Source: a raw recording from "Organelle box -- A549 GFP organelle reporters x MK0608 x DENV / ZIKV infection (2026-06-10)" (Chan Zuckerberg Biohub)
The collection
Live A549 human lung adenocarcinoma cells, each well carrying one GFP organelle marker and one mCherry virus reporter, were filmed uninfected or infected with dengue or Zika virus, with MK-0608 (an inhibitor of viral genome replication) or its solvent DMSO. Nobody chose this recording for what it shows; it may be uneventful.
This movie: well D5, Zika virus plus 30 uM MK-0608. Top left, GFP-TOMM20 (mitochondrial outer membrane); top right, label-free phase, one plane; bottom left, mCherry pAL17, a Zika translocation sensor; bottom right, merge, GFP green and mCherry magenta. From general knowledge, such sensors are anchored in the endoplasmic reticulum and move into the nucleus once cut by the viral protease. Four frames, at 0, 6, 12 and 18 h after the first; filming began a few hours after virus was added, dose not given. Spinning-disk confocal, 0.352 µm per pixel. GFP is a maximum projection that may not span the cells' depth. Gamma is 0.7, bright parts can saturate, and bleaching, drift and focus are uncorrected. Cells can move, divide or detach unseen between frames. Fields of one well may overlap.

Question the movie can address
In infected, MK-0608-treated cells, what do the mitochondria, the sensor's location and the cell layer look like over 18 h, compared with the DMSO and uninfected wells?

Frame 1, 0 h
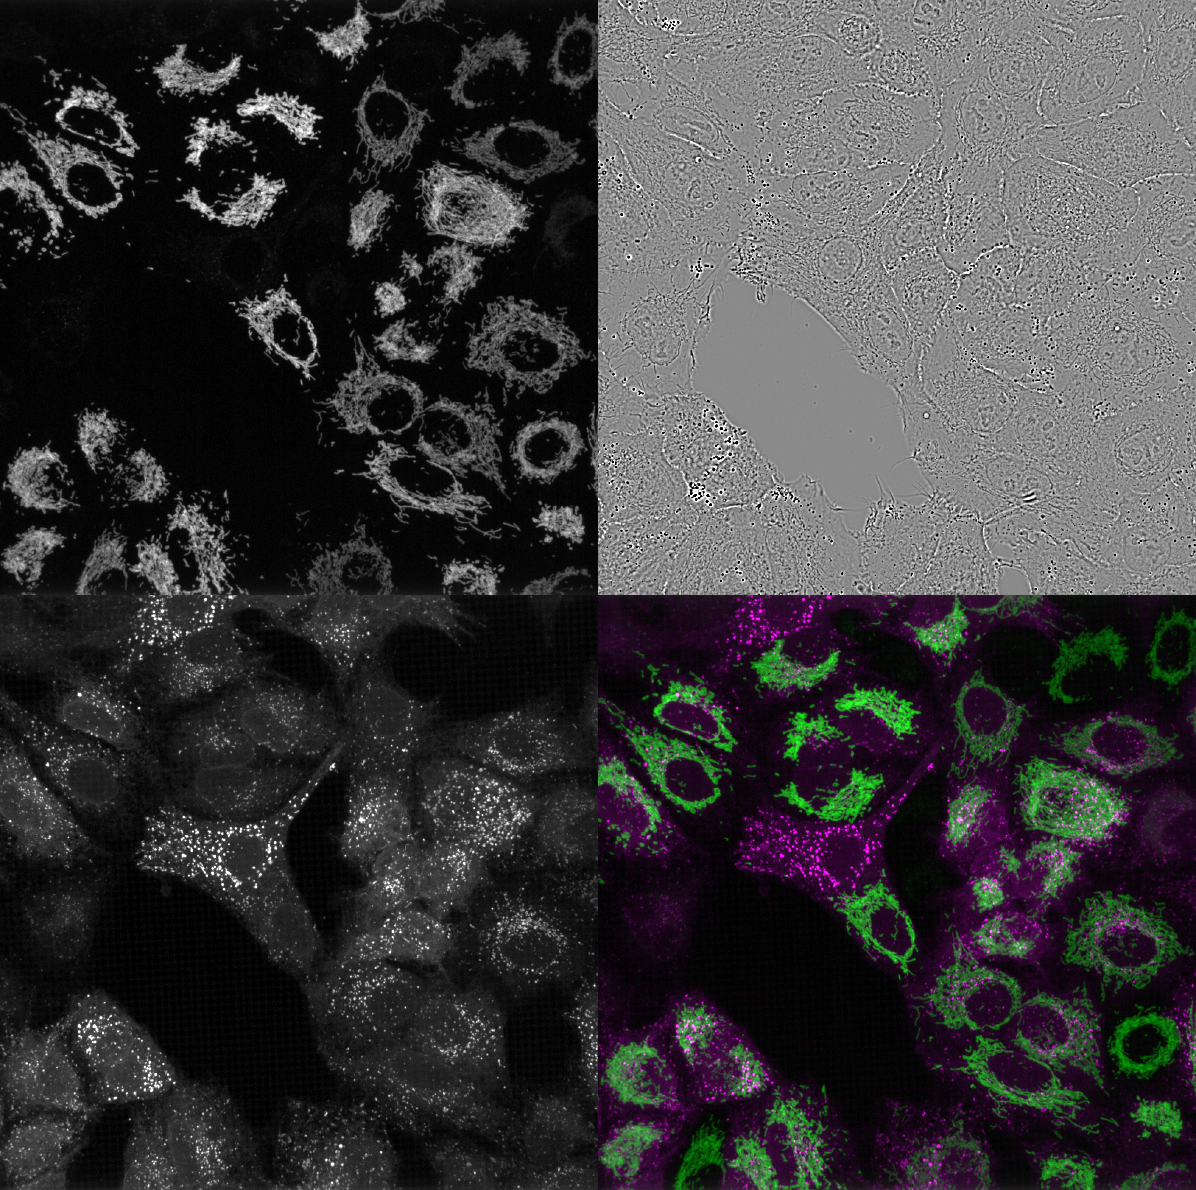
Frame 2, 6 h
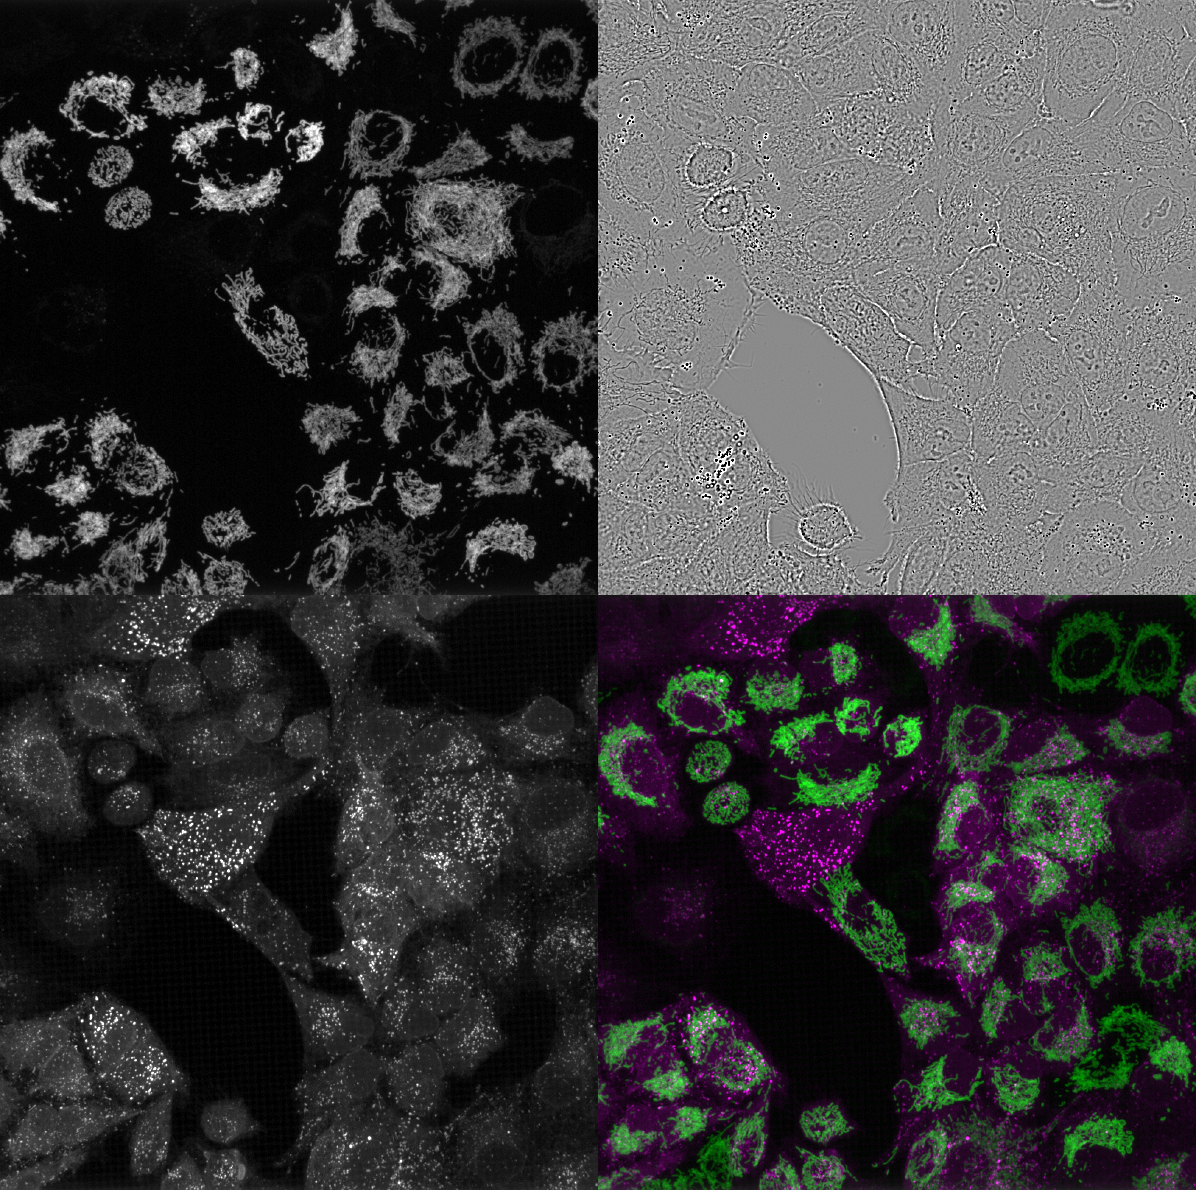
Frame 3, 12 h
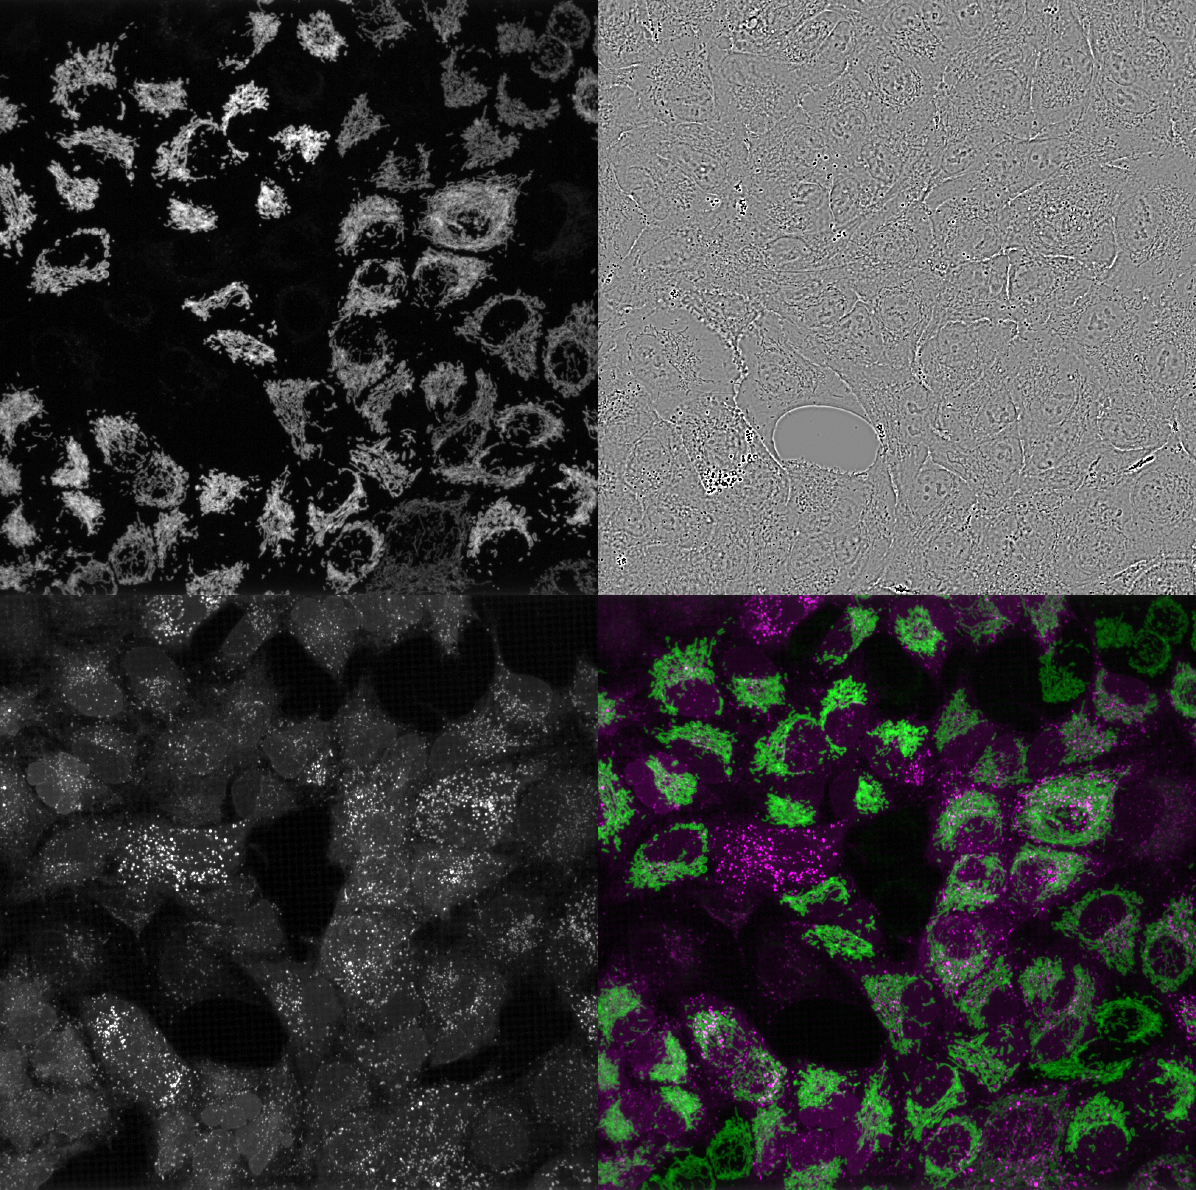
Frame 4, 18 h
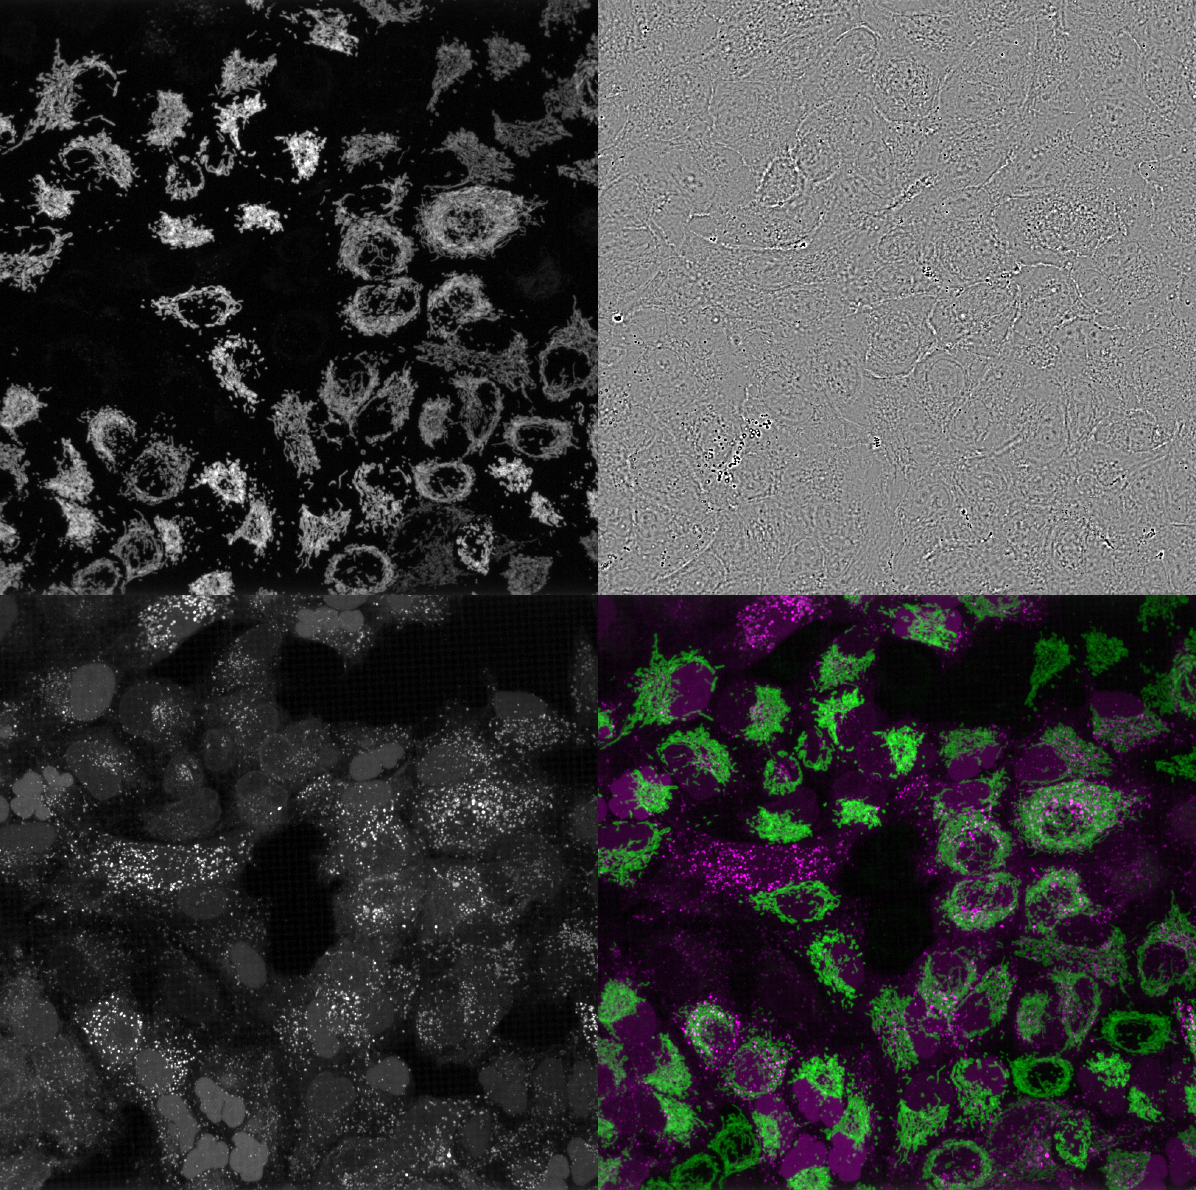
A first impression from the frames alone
Sensor-filled nuclei are often lobed or look like clusters of several round lobes. Several of the nuclei that fill with mCherry are notched or look like clusters of smooth round lobes, already in two nuclei at 12 h and more clearly at 18 h. The background does not predict this. Possible causes are one-sided viral ER pressing on the nucleus, failed cytokinesis or micronucleation, or protease or infection effects on the lamina. Multilobed cells might also simply hold more sensor or be infected more easily. A simpler possibility is that filled sensor makes lobing visible that is hidden in unfilled nuclei, or that neighbouring nuclei overlap. The notes report strongly lobed nuclei in the DMSO-treated infected well too, and few in uninfected fields, which points away from a drug-only effect.

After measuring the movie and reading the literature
Some sensor-filled nuclei in Zika-infected cells are lobed
In Zika-exposed cells, some nuclei that light up with the infection sensor are lobed, and three that could be followed were already lobed before they lit up; whether infection makes lobing more common was not tested.

What could not be tested comes first: whether infection makes lobing more common. That needs nuclei equally visible in filled, unfilled and uninfected cells. My segmentation failed on unfilled nuclei, and there is no DNA, lamina or membrane signal. Each condition is one well.

The shape itself is real. In this drug-treated, Zika-exposed field at 18 h, 6-7 of about 12-14 filled nuclei are notched, bilobed or rosette-like by an unblinded eye count. At 12 h at least two are lobed and part-filled, and a third is lobed with little filling. The upper-left rosette has one outline and one mitochondrial mass. Part of the lower-left 'cluster' is neighbours touching. A projection could superpose or flatten nuclei; it could explain some seams and touching outlines, less easily a rosette that persists in one cell.

It is not a drug-only effect: both DMSO-infected fields show lobed filled nuclei, the second drug field only weakly. Nor is it exclusive to infection: one of two uninfected fields has about two lobed, unfilled nuclei.

Order is the useful result. Three infected nuclei were lobed before filling: a DMSO pair and one in the main movie. Against a simple story, that pair became smoother as it filled, and another main-movie nucleus showed lobing and filling only together at 18 h. Many filled nuclei, including the brightest, stay oval. So filling is neither necessary nor sufficient for lobing, and better visibility must account for some of the apparent link.

The cause is untested. One DMSO-infected nucleus seems to pass from smooth to petals to a fan with no division seen, but six-hour gaps could hide a division, and a second lobed cell lies beside it at 18 h. At both named main-movie sites round cells precede the lobed nuclei, which fits faulty reassembly after division. Concavities tend to face the mitochondria (26 of 38 masks, p=0.008), but not in the main movie alone (5 of 10), with imperfect masks and an obvious geometric bias.

The record has no paper. The nearest work I opened, PMC13288479, describes one-sided clustering of Zika replication vesicles in A549 cells; lobed nuclei were not in the passages returned. Mitotic abnormalities in Zika-infected neural progenitors are reported (PMC5180086, abstract only). What is left as possibly new is small: lobing before sensor filling in three nuclei. My searches were short.

The decisive test is to score the archive's predicted nucleus channel, or preferably a DNA stain, blind to sensor across all fields, then film every 10 minutes with a lamina marker.

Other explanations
1. Visibility bias as the whole story: lobing equally common but hidden in unfilled cells (about 30%). For: lobed unfilled nuclei exist in uninfected and infected cells. Against: readable uninfected rims are mostly ovals, no rosette or petal found, not counted blind.
2. Division errors as the main cause (about 15%). For: round phase-bright cells at 6 h at both named sites before the lobed nuclei at 12 h (2 of 2 sites). Against: one petal nucleus with no division seen; rounding also occurs in uninfected fields; 6 h gaps settle nothing.
3. Overlapping neighbours or projection (under 5% for all cases): true of part of the lower-left group; a projection can flatten folds or superpose nuclei. Smooth single outlines persisting over 6 h in one cell argue against it for the rosettes.
4. Drug effect (under 5%): at least as strong in 2 of 2 DMSO-infected fields; no clear case in the one uninfected drug field.
5. Dying-cell fragmentation: explains a few fragmented nuclei in C5_9 at 18 h, not the attached main-movie rosette cell with bright mitochondria.
6. Protease acting on lamina or pores: not testable here.

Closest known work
Nearest opened: PMC13288479 (keyword reading; abstract): Zika and West Nile replication vesicles cluster on one side of the nucleus in A549 and other cells. Same: virus, cell line, one-sided cluster. Differs: passages returned do not describe lobed nuclei. Left as new: only that some nuclei are lobed before a translocation sensor fills them, in 3 followed nuclei.
PMC10754076 (opened by keyword): perinuclear main replication compartment in live cells; no match for nuclear deformation terms.
PMC13517270 (opened by keyword): Zika NS3 builds a compartment beside the nucleus; no match for nuclear shape terms.
PMC9640912 (opened by keyword): live ER-anchored flavivirus reporter entering the nucleus; lobing not in passages returned.
PMC7381349 (opened by keyword): PML bodies, mitochondria, lipid droplets; nuclear lobing not in passages returned.
Not opened, abstract only: PMC5180086 (mitosis abnormalities in Zika-infected neural progenitors); PMC7354628 (viral protease and nuclear pore proteins); PMC11647624 (vimentin at the concave side of lobed cancer nuclei, no virus); PMC12968617 (vimentin cage in dengue and Zika infection).

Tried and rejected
Two automatic segmentations failed on puncta and unfilled cells and cannot give an uninfected rate; a check also flagged 'low-solidity' objects in uninfected fields (for example 3 of 4 in uninfected DMSO at 18 h), not verified as nuclei. Seeded segmentation: below 0.92 were 13 of 26 in C5_9, 10 of 26 in C5_6, 2 of 7 in D5_13, 10 of 12 in the main movie; hand-chosen seeds and merged masks, so not prevalences; D5_13's two low values look mask-inflated. Solidity also missed one mild notch (0.93). Rejected: drug as cause; filling as cause. Not rejected: visibility bias, division errors. Display: gamma and fixed contrast do not change outlines, though low brightness hides unfilled ones.

